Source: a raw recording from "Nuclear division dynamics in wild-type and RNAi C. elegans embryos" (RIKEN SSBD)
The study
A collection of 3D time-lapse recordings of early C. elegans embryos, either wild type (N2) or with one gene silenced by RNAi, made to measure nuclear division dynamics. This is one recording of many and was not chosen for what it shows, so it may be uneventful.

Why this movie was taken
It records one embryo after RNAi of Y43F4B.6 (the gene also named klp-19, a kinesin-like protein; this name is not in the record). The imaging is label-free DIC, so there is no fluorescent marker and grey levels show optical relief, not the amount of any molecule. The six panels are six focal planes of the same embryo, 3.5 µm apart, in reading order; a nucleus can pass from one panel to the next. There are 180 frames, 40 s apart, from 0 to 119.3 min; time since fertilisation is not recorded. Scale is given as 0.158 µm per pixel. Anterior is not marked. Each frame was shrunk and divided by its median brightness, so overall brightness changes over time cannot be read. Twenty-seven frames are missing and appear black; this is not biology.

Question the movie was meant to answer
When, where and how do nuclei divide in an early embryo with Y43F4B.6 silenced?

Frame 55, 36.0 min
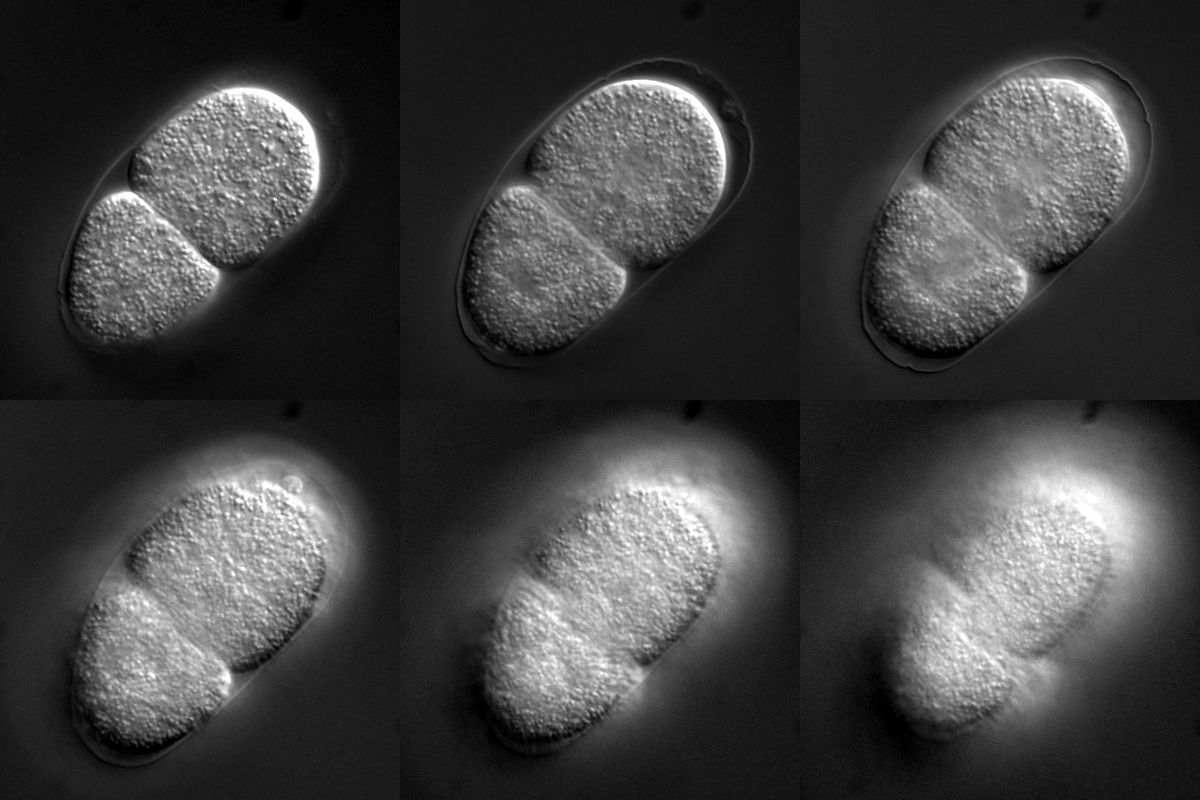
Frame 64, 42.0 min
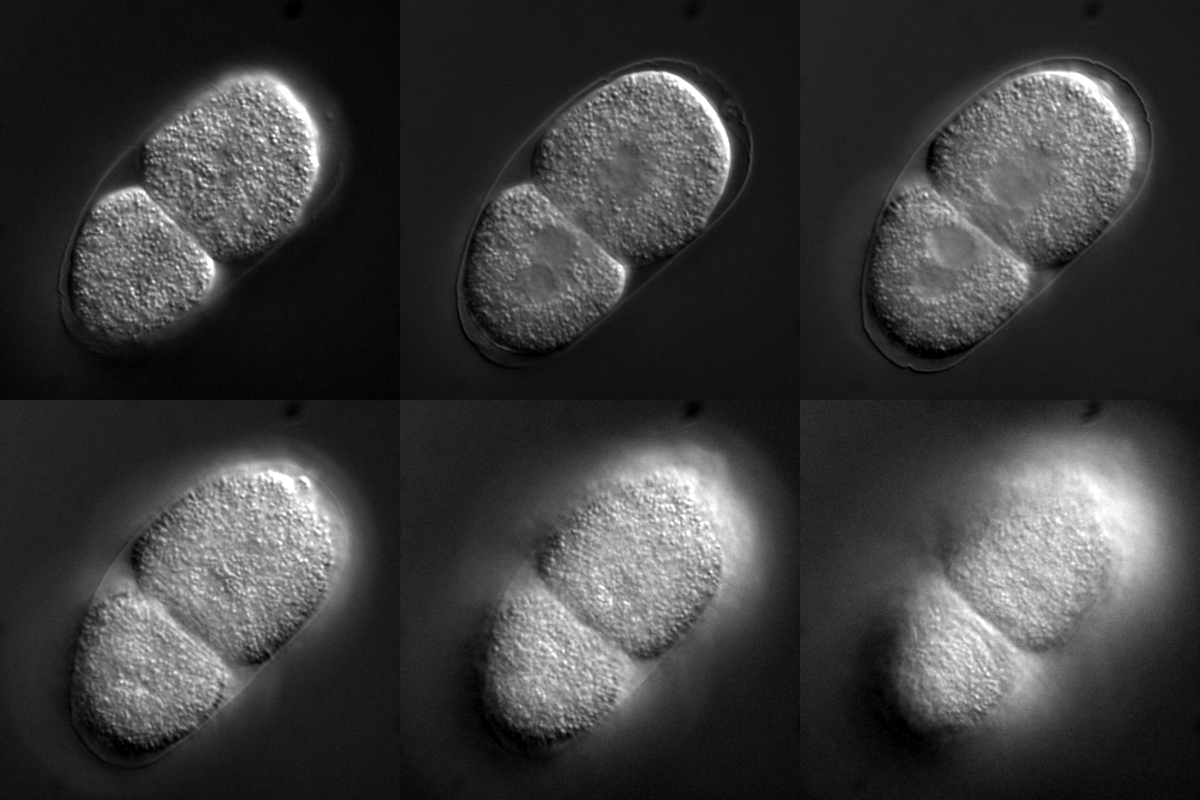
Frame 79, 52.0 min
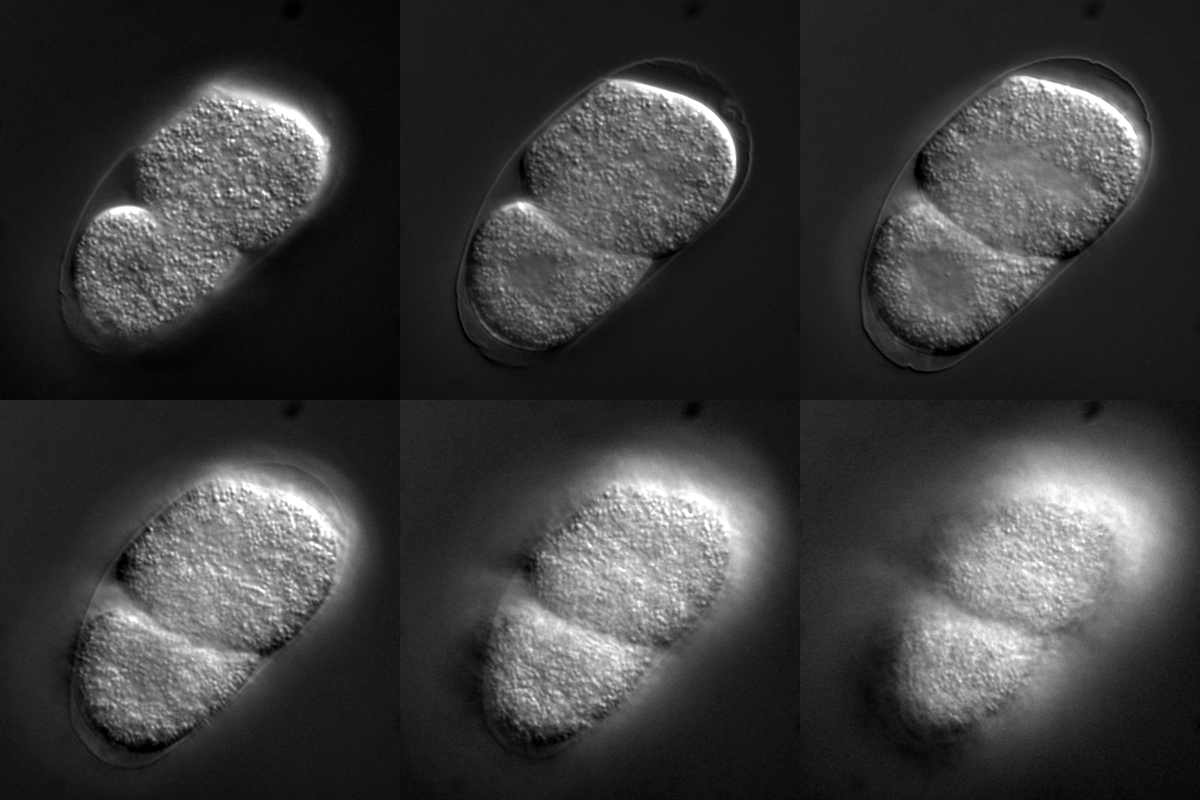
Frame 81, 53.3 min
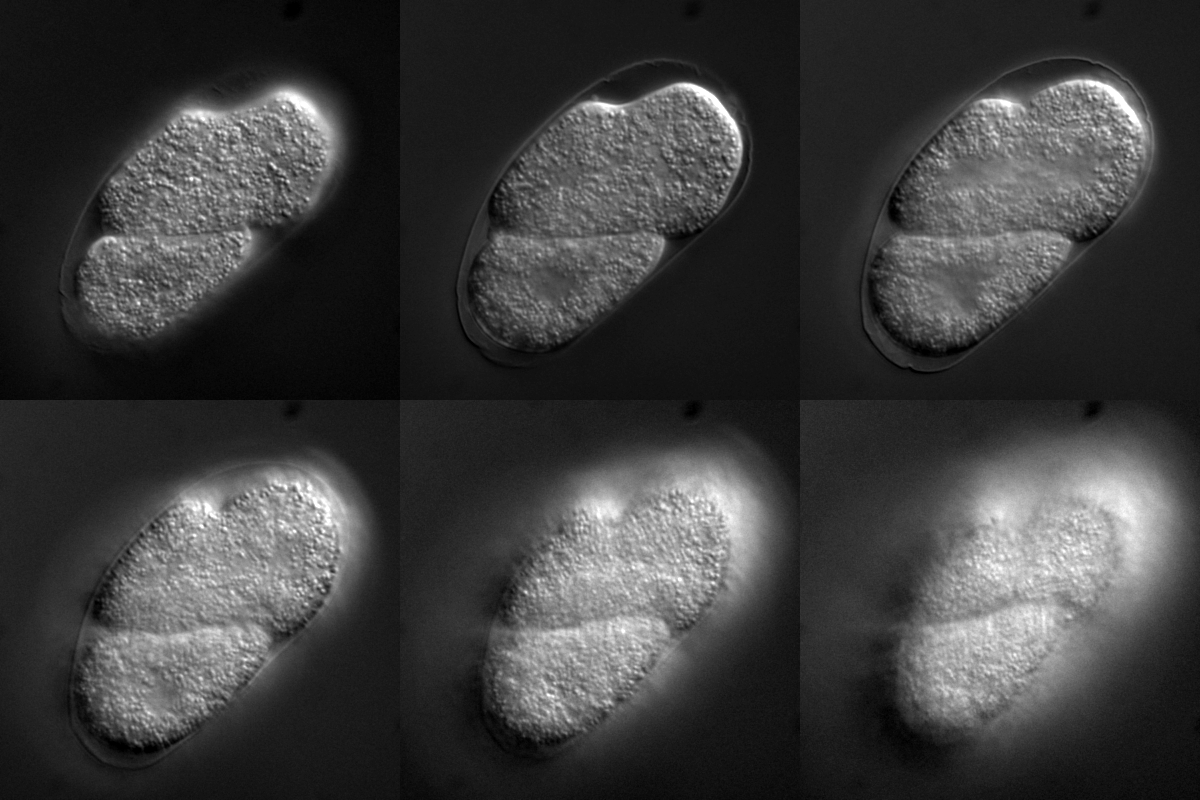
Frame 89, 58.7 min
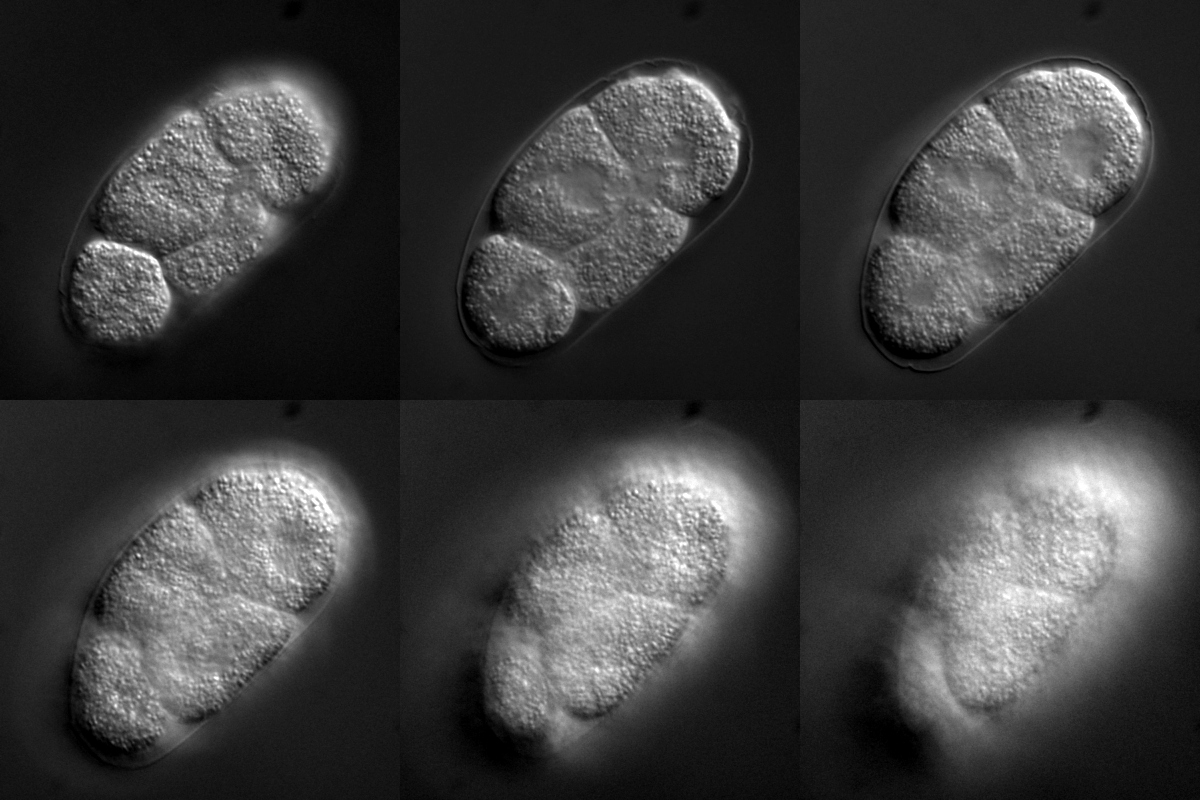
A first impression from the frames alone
P1 carries two adjoining granule-free compartments instead of one nucleus. Seen: from about 40.7 min P1 shows two smooth areas. They move inward together and at 46.0-47.3 min press against each other across a thin straight boundary. Known: wild-type P1 has one round nucleus, and KLP-19 loss is reported to leave lagging chromosomes. Inference: chromosomes were wrapped as two masses after the first anaphase, or the parental genomes stayed apart. The main caution is that one smooth area could be an enlarged centrosome region beside a single nucleus during centration and rotation. Knockdown is unmeasured, and a second embryo with the same RNAi was noted to have single nuclei.

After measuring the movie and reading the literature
One cell keeps two touching nuclei
In one of two worm embryos treated to silence the motor-protein gene klp-19, and in none of four untreated ones, the rear cell of the two-cell stage held two nucleus-like bodies pressed together across a thin wall instead of one round nucleus; what they contain and what caused them were not tested.

What could not be tested comes first: this label-free movie has no chromatin, envelope, centrosome or parental marker, the knockdown is unmeasured, and a second embryo with the same RNAi is normal. The cause and content of what follows are therefore inferred.

After the first division a worm embryo normally packs maternal and paternal chromosomes into one round nucleus per cell. Here the posterior cell, P1, holds two smooth, granule-free bodies from about 39 min. At frames 62-64 granules separate them; they move together to the AB boundary and then to the cell centre, where at 69-72 they press against each other across a thin straight line. This was seen in 1 of 6 embryos: 1 of 2 with the RNAi, 0 of 4 wild type. Single focal planes were used, without projection; the pair persists over frames and in two planes, so excerpting or scaling does not explain it. Planes 3.5 um apart could hide a stacked pair in a control or in AB.

An oriented ridge filter scored the line 38-56 at frames 70-73, like the wall between this embryo's pronuclei (41-47 at 36-38). Of 36 measurements on single P1 nuclei in five embryos, 35 scored 9-22 and one 33.5. Against this, frames 67-69 scored only 23-34, the pronuclei at 39-40 only 17-26, and one lobe centre 37; interface discs were placed by hand, control discs automatically. Combined area overlaps single nuclei. The observation stands on the images and on 4 of 7 measured frames.

Two nuclei is the best reading (about 80%). 'Paired nuclei' is established: if the membrane between the pronuclei does not open at metaphase, the parental genomes re-form separately (PMC7544505; PMC8956289). Opening depends on chromosome alignment and fails without HCP-3; KLP-19 depletion disturbs alignment and leaves lagging chromosomes (PMC10634869). Pairing in one cell only is also known, in 9% of lamin-mutant embryos. The main alternative is missegregated chromosomes forming the second nucleus, favoured by AB having no convincing pair. A centrosome region beside one nucleus is unlikely but not excluded. The line is lost by 74, and later nuclei look single.

This embryo spent about 19 rather than 12 min at the two-cell stage (by eye), so general ill health remains possible. The record gives no phenotype; the source paper was not found, and Rahman 2015 could not be opened. The nearest opened paper is PMC8956289; all that is left as new is one example under klp-19 RNAi, worth a count of paired nuclei with envelope and histone markers.

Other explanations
1. Missegregated or lagging chromosomes wrapped as a second P1 nucleus (about 30%). For: lagging chromosomes are the published KLP-19 phenotype, and AB seems unpaired. Against: the lobes are nearly equal, whereas lagging material would usually form a small body. Both daughter nuclei sit close to the cleavage plane, but this is not specific: the sibling's AB nucleus does too.
2. One nucleus plus an enlarged centrosome region (about 8%). For: a clear area can flank a P1 nucleus during centration and rotation. Against: sharp edge, straight interface, similar size, two planes, none in 5 comparison P1 cells.
3. One lobed or folded nucleus (about 7%). For: continuous outline at 74-77. Against: granules between the bodies at 62-64. The line could fade by tilt, merging or the onset of breakdown.
4. Focus, splice, projection or display artefact or other (about 5%). No projection or averaging was used: these are single planes. Shrinking and median scaling cannot make a line in one nucleus only; no frame from 57 to 79 is missing; the pair persists over frames and in two planes. Planes 3.5 um apart could, however, hide a pair stacked in depth in AB or in a control, so their absences are weaker than the presence here.
Across all of these, the cause (RNAi, or sporadic or mounting stress) cannot be decided with 1 of 2 embryos; the about 19 min two-cell stage fits either a stronger knockdown or ill health.

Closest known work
Nearest opened: PMC8956289. Same: paired nuclei at the two-cell stage, including embryos with a pair in one cell; scission between pronuclei depends on chromosome alignment and is prevented in hcp-3(RNAi), citing Rahman 2015. Differs: lamin 8A, reduced pulling forces or hcp-3, with fluorescent markers; the passages read do not test klp-19. Left as new: only a single DIC example under klp-19 RNAi.
PMC7544505 (opened). Same: paired nuclei after failed lamina disassembly; says gap formation depends on alignment. Differs: plk-1/lmn-1; no passage on klp-19 was returned.
PMC10634869 (opened). Same: klp-19(RNAi), congression failure and lagging chromosomes in the first division. Differs: the passages returned describe no paired nuclei; figures not seen.
PMC10355831 and PMC10488725 (queried): no match for the terms asked.
Rahman et al. 2015, Mol Biol Cell (not opened; not returned by): the key unread paper, which could include klp-19.

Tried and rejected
Granularity maps show two low-texture wells at 62-63 and 70-72 but merge them at 67-69, so they do not prove two bodies. Automatic areas often merge the lobes and depend on the threshold; an enlarged combined nucleus was considered and not claimed because the ranges overlap, most of all with the RNAi sibling. A first version of the line test returned nothing and was replaced by a check. AB was checked in four planes: ambiguous at 61-65, not claimed. Inheritance to the four-cell stage: not seen.

